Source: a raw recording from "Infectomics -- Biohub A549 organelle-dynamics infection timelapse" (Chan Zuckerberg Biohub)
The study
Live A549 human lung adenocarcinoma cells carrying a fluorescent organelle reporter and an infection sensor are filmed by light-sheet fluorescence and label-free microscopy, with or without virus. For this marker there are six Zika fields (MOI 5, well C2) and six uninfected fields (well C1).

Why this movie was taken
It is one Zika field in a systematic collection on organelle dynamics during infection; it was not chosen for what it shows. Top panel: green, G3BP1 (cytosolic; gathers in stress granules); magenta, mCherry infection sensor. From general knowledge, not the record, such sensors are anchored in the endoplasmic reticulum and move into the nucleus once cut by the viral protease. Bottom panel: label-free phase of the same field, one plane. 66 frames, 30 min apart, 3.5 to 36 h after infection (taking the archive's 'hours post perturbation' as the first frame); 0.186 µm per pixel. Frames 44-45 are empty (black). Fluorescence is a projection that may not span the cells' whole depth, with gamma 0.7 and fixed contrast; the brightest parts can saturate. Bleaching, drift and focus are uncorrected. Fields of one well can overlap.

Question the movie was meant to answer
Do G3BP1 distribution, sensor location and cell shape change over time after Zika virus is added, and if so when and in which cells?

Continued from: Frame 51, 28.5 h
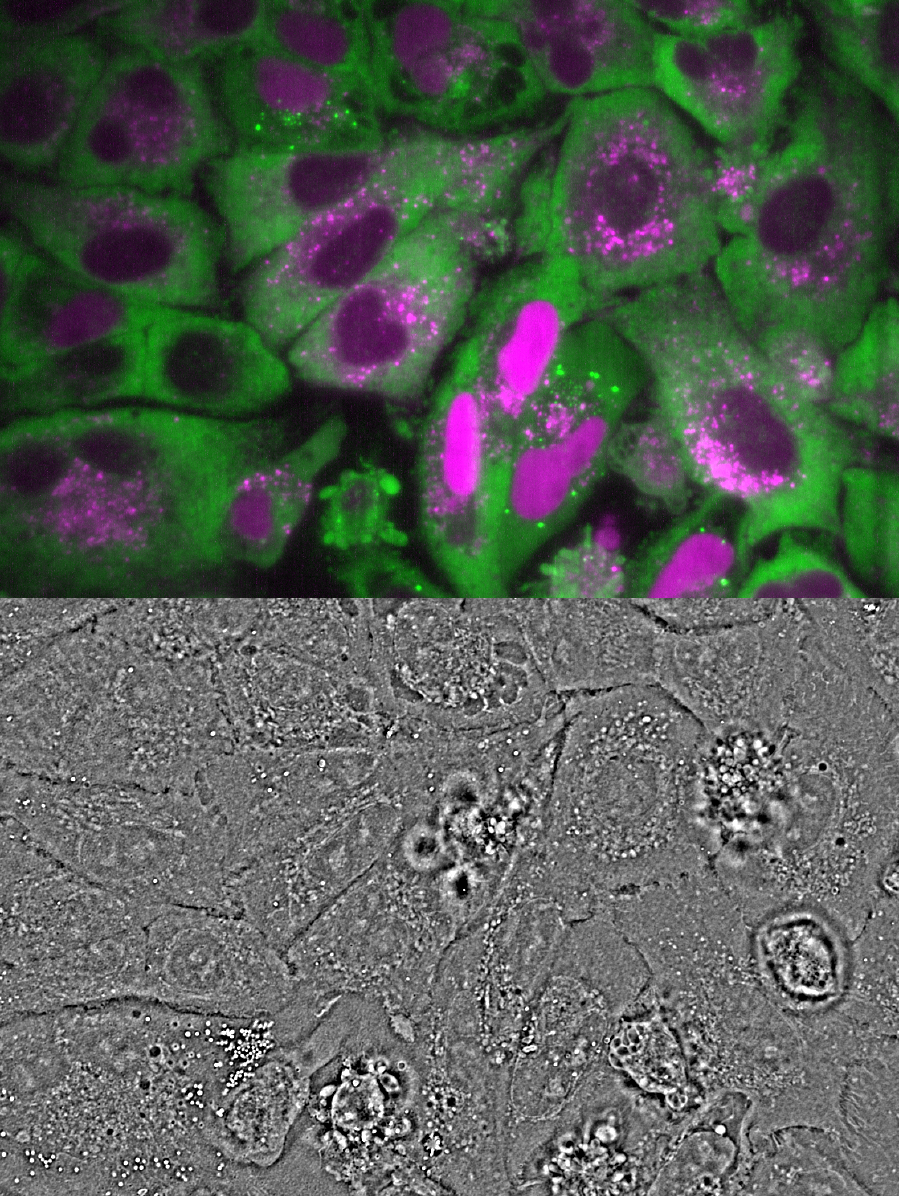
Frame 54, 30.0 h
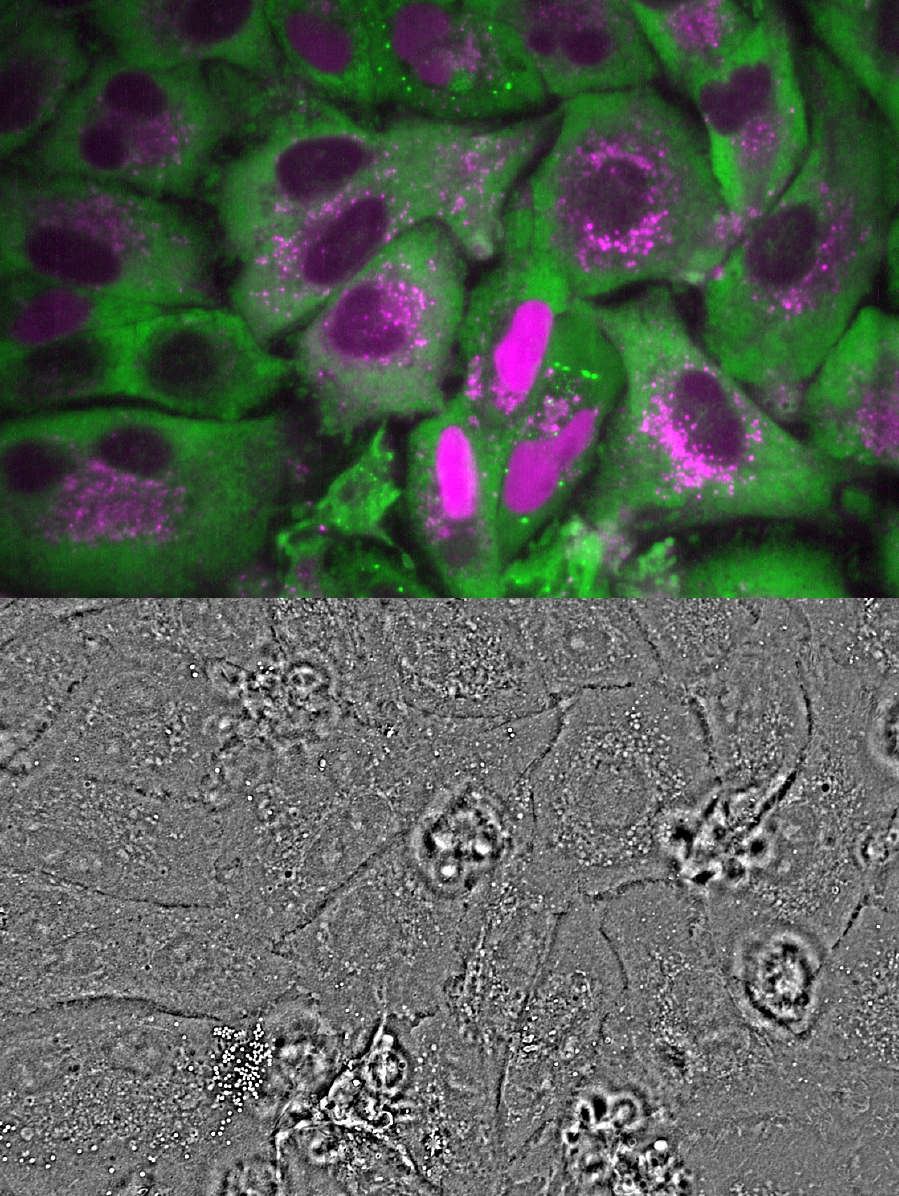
Death continues one cell at a time, taking three more infected-looking cells. By 29.0 h the bright-nucleus cell at the lower edge and the shrunken lower-left cell had both broken into blebs and lost their filled nuclei. The granular upper-left cell kept its nucleus and G3BP1 granules through 29.5 h, but by 30.0 h only a bleb cluster remained in phase. Collapse within one frame fits apoptosis, probably triggered by infection, though a lytic death is not excluded. Old remnants show little G3BP1, suggesting leakage through failed membranes, unless they lie above the projected depth.

Death order still does not follow sensor level or granules: the paired bright nuclei survive, as does the granular cell beside them. The vacuolated upper cell even recovered, losing nearly all its holes by 30.0 h, so vacuoles there were reversible. Its juxtanuclear G3BP1 patch persists as a cluster of fine dots, with separate granules scattered through the cytoplasm; a stable G3BP1-rich compartment beside the nucleus therefore coexists with ordinary-looking granules.

Low-sensor cells keep dark nuclei and spread into vacated space, including the puncta-rich cell right of the pair.

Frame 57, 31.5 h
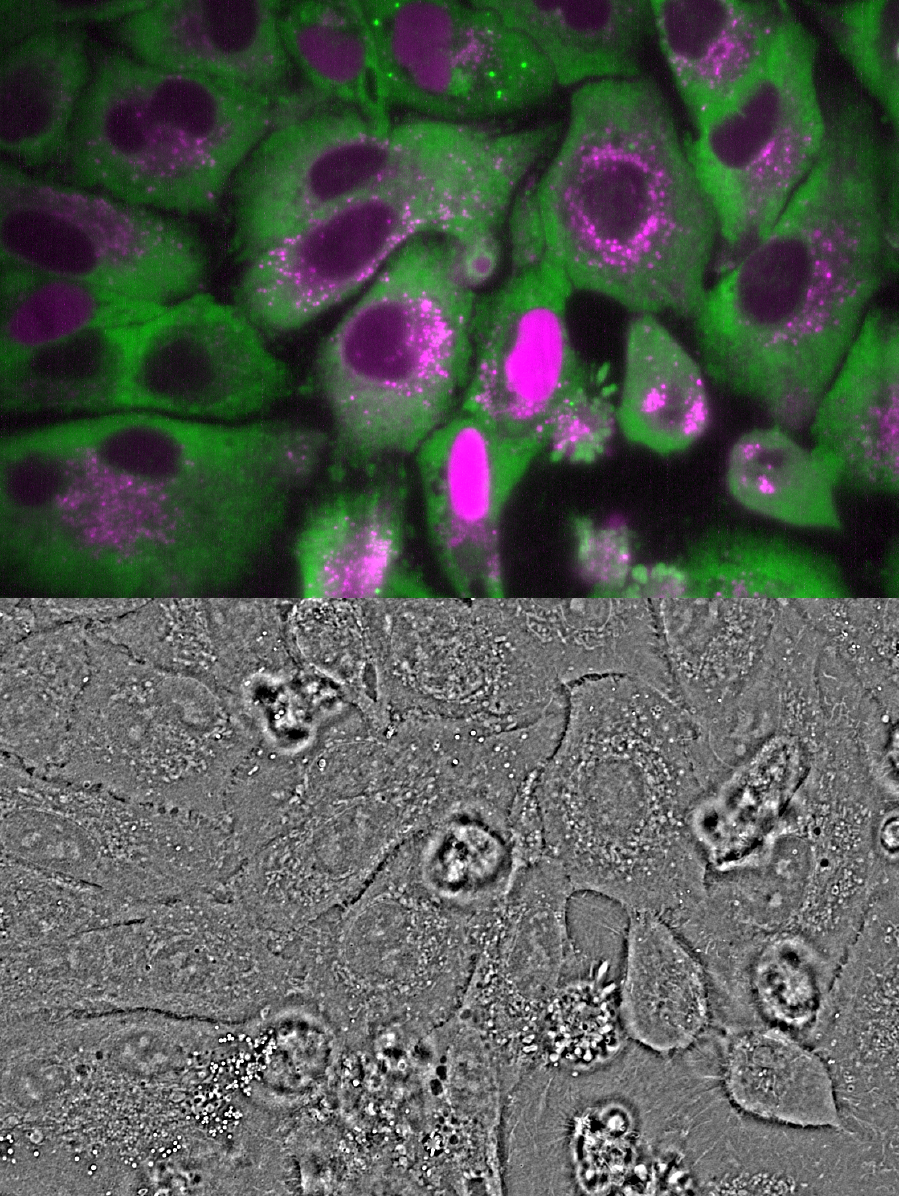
Division and death now occur side by side. The granular cell beside the paired bright nuclei kept its large nucleus and G3BP1 granules until 30.0 h. By 30.5 h it had collapsed into blebs, with no recognisable nucleus and only remnants of G3BP1 and sensor puncta. The abruptness again fits apoptosis, so surviving repeated granule changes did not protect it.

Its puncta-rich, low-sensor neighbour instead divided. Still flat at 30.5 h, it had narrowed by 31.0 h and lost its clear nucleus; its puncta formed two clusters on either side of the middle, as expected of vesicles partitioned toward the spindle poles. By 31.5 h two cells had separated, each inheriting puncta, while thread-like retraction fibres remained around them. Whether this cell was uninfected or at an early stage is unknown.

Death and mitotic retraction together enlarged the cell-free gap. The paired bright nuclei remain intact, and the upper cell retains fewer G3BP1 granules, consistent with partial disassembly or fusion.

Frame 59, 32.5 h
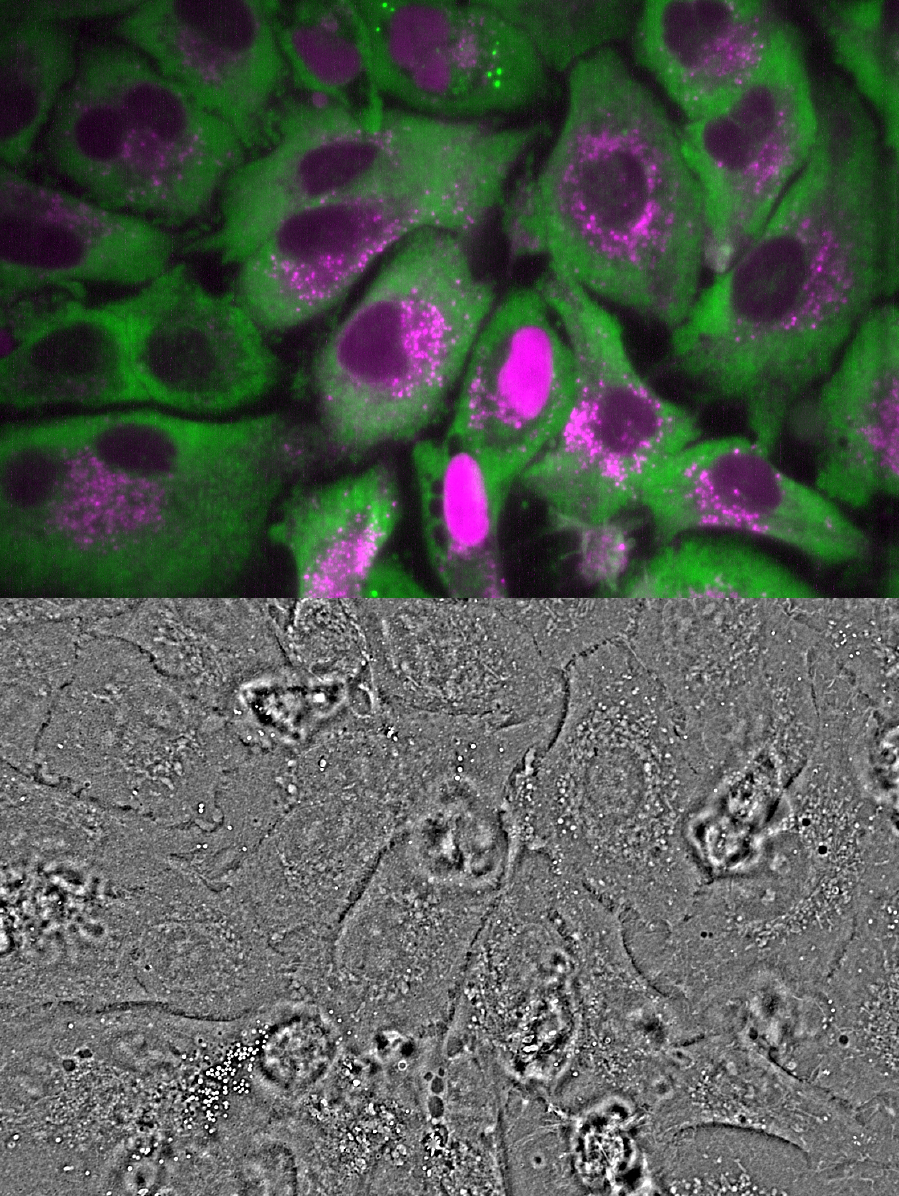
The new daughters have completed mitotic exit: by 32.0 h each had flattened around a re-formed, mCherry-poor nucleus, and the puncta that had clustered at two sites in each cell had dispersed around it. By 32.5 h they had spread against the paired bright-nucleus cells and each other, filling much of the space left by death and rounding. Their dark nuclei show no sensor activation, though early infection cannot be excluded.

Death meanwhile claimed a left-edge cell with only modest nuclear mCherry. It was intact at 32.0 h; by 32.5 h its nucleus was gone and a bleb cluster occupied its place in phase, again fitting apoptosis. Strong nuclear signal is therefore not required for death.

The paired bright nuclei remain intact, but round G3BP1-free holes now line one side of the lower nucleus, probably vacuoles. These could signal stress, although vacuoles were reversible in the upper cell, which still holds a few large G3BP1 granules.

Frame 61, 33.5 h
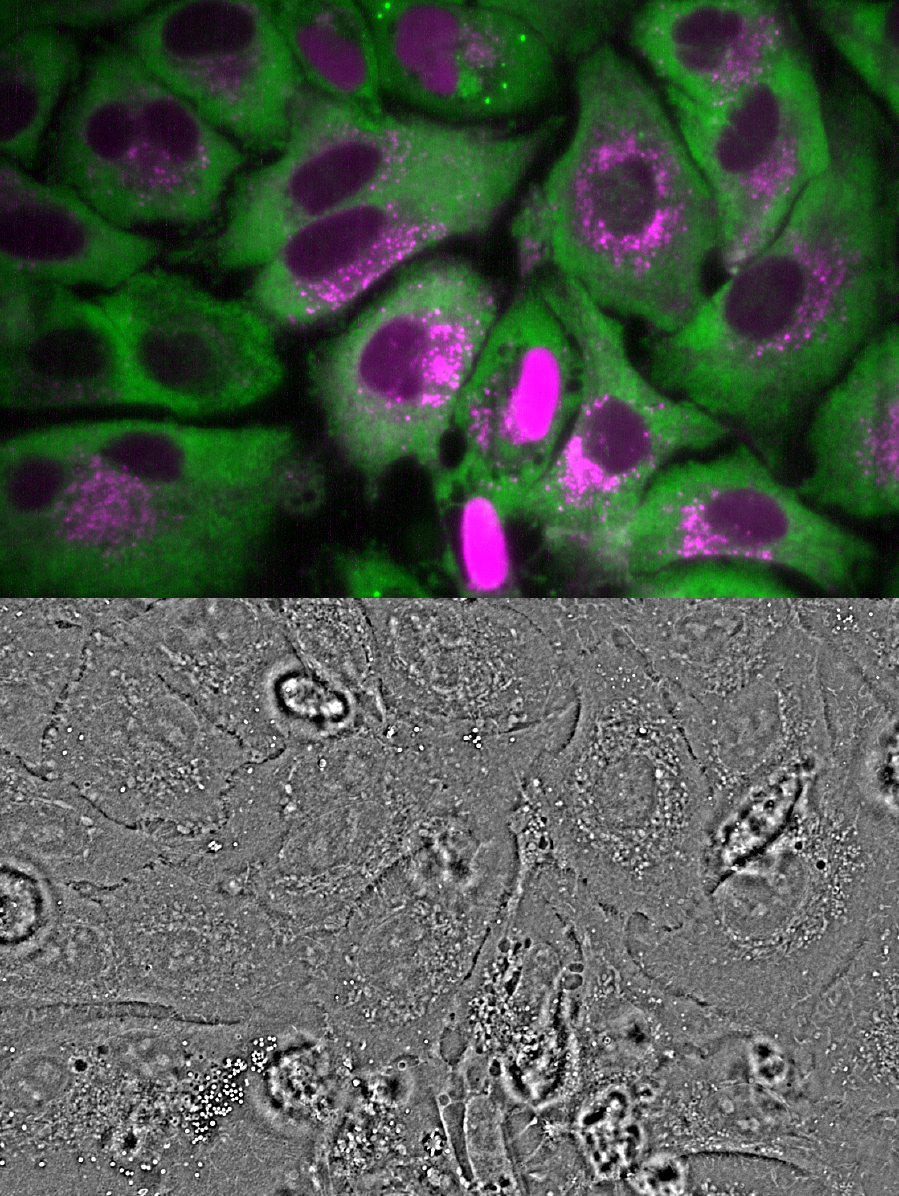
Vacuolation is spreading through the paired bright-nucleus cells, probably a sign of stress from advanced infection. At 32.5 h the G3BP1-free holes lined only the lower nucleus. By 33.5 h similar holes flank the upper nucleus and a large one lies between the two, matched by round vesicles in phase. Swollen ER or endosomes are possible, as ER-derived vacuoles are reported for Zika (PMC6971992), but part of the largest hole may be a gap between cells. The lower nucleus now sits in G3BP1-poor surroundings, yet both nuclei stay smooth and filled with mCherry, arguing against membrane rupture or apoptosis so far.

The puncta-rich cell at the lower edge narrowed to a fan with ribbed G3BP1 at 33.0 h and had left view by 33.5 h, opening a gap. Retraction or migration fits, with no blebbing seen.

The low-sensor daughters stay spread with mCherry-poor nuclei. The upper cell keeps a few large G3BP1 granules and its juxtanuclear cluster without clear loss, so condensation there has become long-lived, while dead remnants have rounded up.

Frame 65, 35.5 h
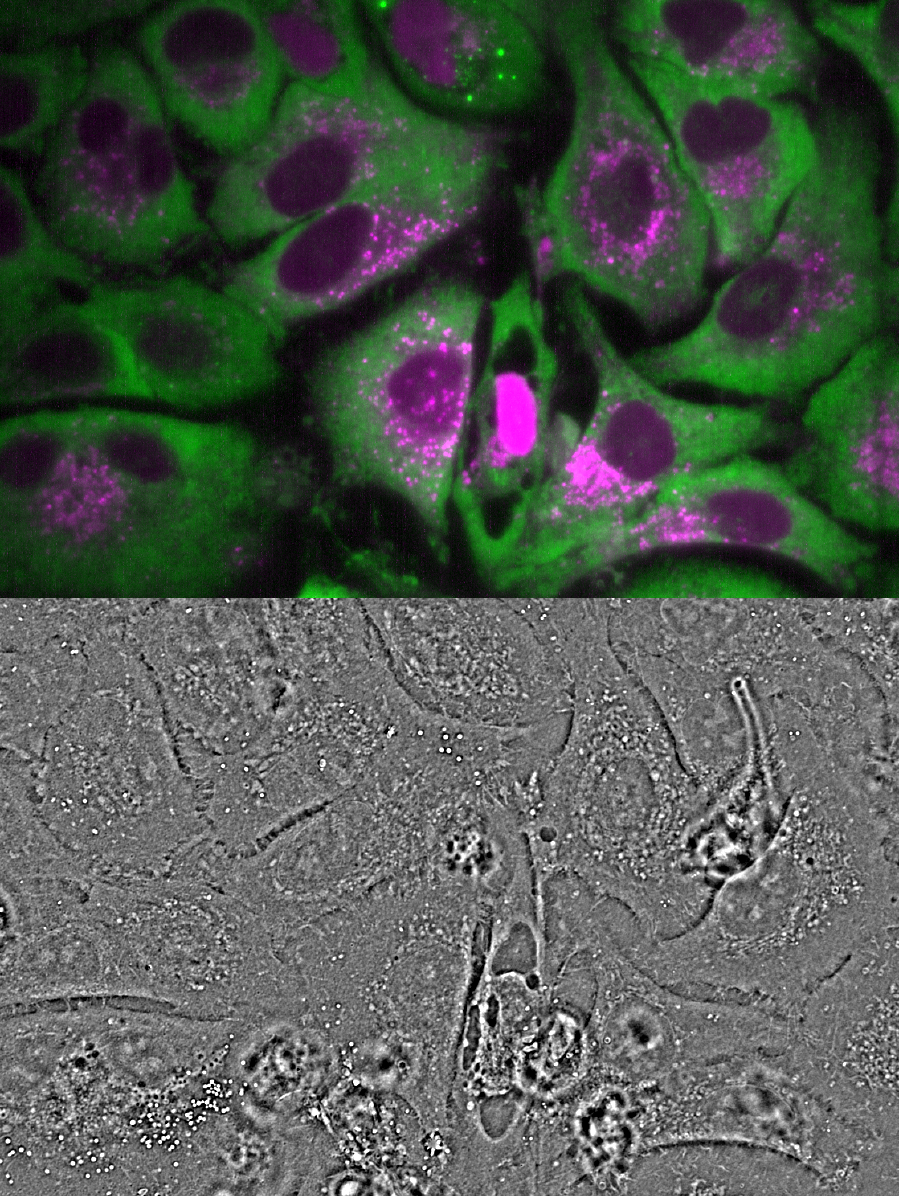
Vacuolation in the upper bright-nucleus cell is now severe. The small G3BP1-free holes at 33.5 h gave way to larger ones by 34.5 h, and by 35.5 h one large cavity caps each end of the nucleus, matched by smooth compartments in phase. Swelling and fusion would fit, as in the paraptosis-like vacuolation of ER-derived membranes reported for Zika (PMC6971992), though holes through a thinned cell are possible. G3BP1 is squeezed into a thin rim without clear granules, and slits have opened as the cell narrows away from its neighbours. The nucleus is smaller, about 94 µm² against 112 µm² at 33.5 h, and notched beside the upper cavity but still filled with mCherry, so its envelope has probably not ruptured. The large hole between the pair joined a slit by 34.5 h, so it was probably a gap. The lower paired nucleus, still filled, slid out of view.

The low-sensor daughters keep mCherry-poor nuclei, and the upper cell's G3BP1 granules persist. Small G3BP1 specks showed at 34.0 h in a low-sensor cell at the left but were not evident at 35.0 h, so brief condensation may occur without a strong sensor signal.

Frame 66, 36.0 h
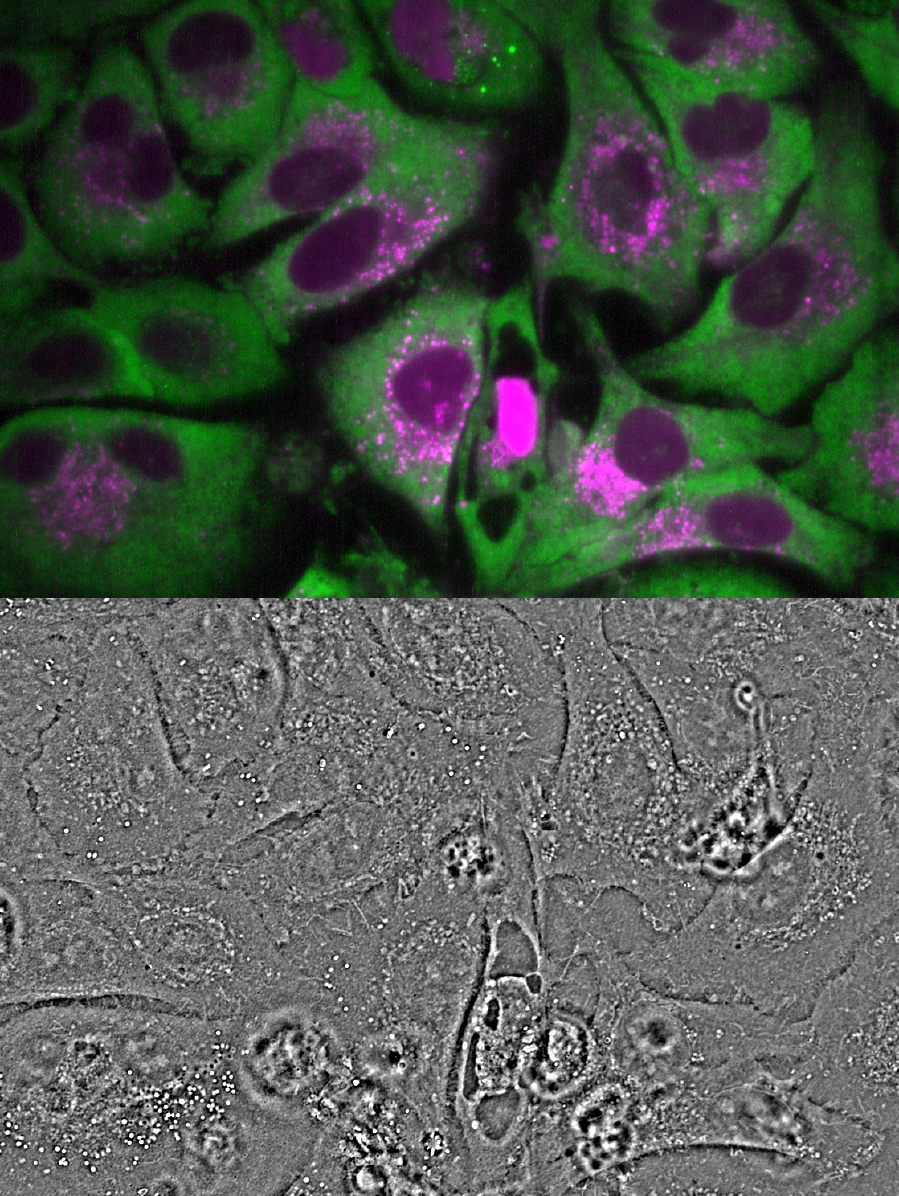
The upper bright-nucleus cell survives to the last frame, but its vacuoles are still remodelling. The cavity above the nucleus has become longer and lobed, as swelling or fusion with a smaller compartment would produce, and the nuclear end facing it is now flat rather than notched, suggesting that the cavity presses on it. A G3BP1-free slit along its left flank has also lengthened. The nucleus stays smooth and filled with mCherry, with no blebbing, so vacuolation has not yet led to collapse. The slit separating this cell from its left neighbour has narrowed, so the withdrawal noted at 35.5 h has partly reversed on that side.

The low-sensor daughters remain spread, with no clear nuclear mCherry gain, and the upper cell keeps a few G3BP1 granules. At 36 h the field therefore still holds cells in very different states, probably reflecting unequal infection, although sensor brightness has predicted neither the timing of granules nor the order of death.

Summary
Zika's protease, made as the ER-translated polyprotein matures, should free mCherry from its ER anchor to enter nuclei, while stalled translation should condense G3BP1 with mRNA. Until 8.0 h neither reporter clearly responded, and cells migrated, divided and closed the gap. Nuclear mCherry then climbed steadily in one cell, up about 30% at 9.5 h, doubled by 11.5 h and far above its neighbours by 15.0 h; by 19.5 h several other cells had brightened. G3BP1 granules first appeared at 19.0 h, in the narrow cell and one at the right edge, and in more cells from 22.0 h, then dispersed, coarsened or persisted cell by cell. Deaths began at 27.0 h and clustered around 28-30.5 h, mostly as collapse into blebs within a frame or two, probably apoptosis. The paired bright-nucleus cells outlasted most others but became vacuolated from 32.0 h. One still had an intact nucleus at 36 h; the other had left view. Low-sensor cells meanwhile divided, spread into vacated space and kept mCherry-poor nuclei.

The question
The movie largely answers it for this field: all three features changed, but only in some cells. Sensor relocation came first, weak at 9.5 h and strong in the puncta-rich cell by 15.0 h and in several cells at 19.5 h. G3BP1 granules followed at 19.0 h, 22.0-22.5 h and 24.5 h, where the nucleus could be seen in cells whose nuclear mCherry had already risen, one only modestly; brief specks in a low-sensor cell at 34.0 h are a possible exception. Cell shape changed from 18.0-19.5 h (holes, ragged margins), with reversible cavities at 22.5-26.5 h, blebbing at 27.0-30.5 h and vacuoles at 32.0-36.0 h. In sampled frames of three uninfected fields, nuclei did not fill with mCherry, no comparable granules formed and no wave of blebbing occurred, although one cell rounded and broke up or divided near the end. Two other Zika fields did show filled nuclei. This supports an effect of infection, but a viral stain is still needed to say which cells were infected. Background steps in the sensor channel (9.5, 18.5 and 33.5 h, in uninfected fields too), two empty frames, projection depth and cells leaving view limit timing. G3BP1 dimming is not evidence of infection, since it also occurs in uninfected fields.

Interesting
1. Sensor brightness did not predict death order: the paired bright nuclei outlived cells with modest signal. Sensor brightness may reflect reporter expression as much as viral load, or some cells may resist apoptosis. I am confident of the mismatch here, but not of its cause. Test by tracking many cells with a caspase reporter, then staining viral RNA and normalising to total sensor.

2. Sister cells seemed to share sensor state but not fate. Both daughters of the 18.0 h division brightened and made granules, yet died two hours apart, at 28.5 and 30.5 h; the paired bright nuclei belong to the teardrop daughters; the 31.5 h daughters both stayed dark. Inherited infection or reporter level could explain the shared state. I am moderately unsure, with few pairs. Test by comparing sisters with unrelated neighbours across fields.

3. Large G3BP1-free cavities pressed on an intact, mCherry-filled nucleus by 36.0 h, and similar cavities in the brightest cell had closed before it died. This could be paraptosis-like ER swelling, reported for Zika (PMC6971992), in cells that can also die by blebbing. The cavities are clear, but their origin is not. Test with ER and endosome markers in three dimensions, and with vacuolation inhibitors.

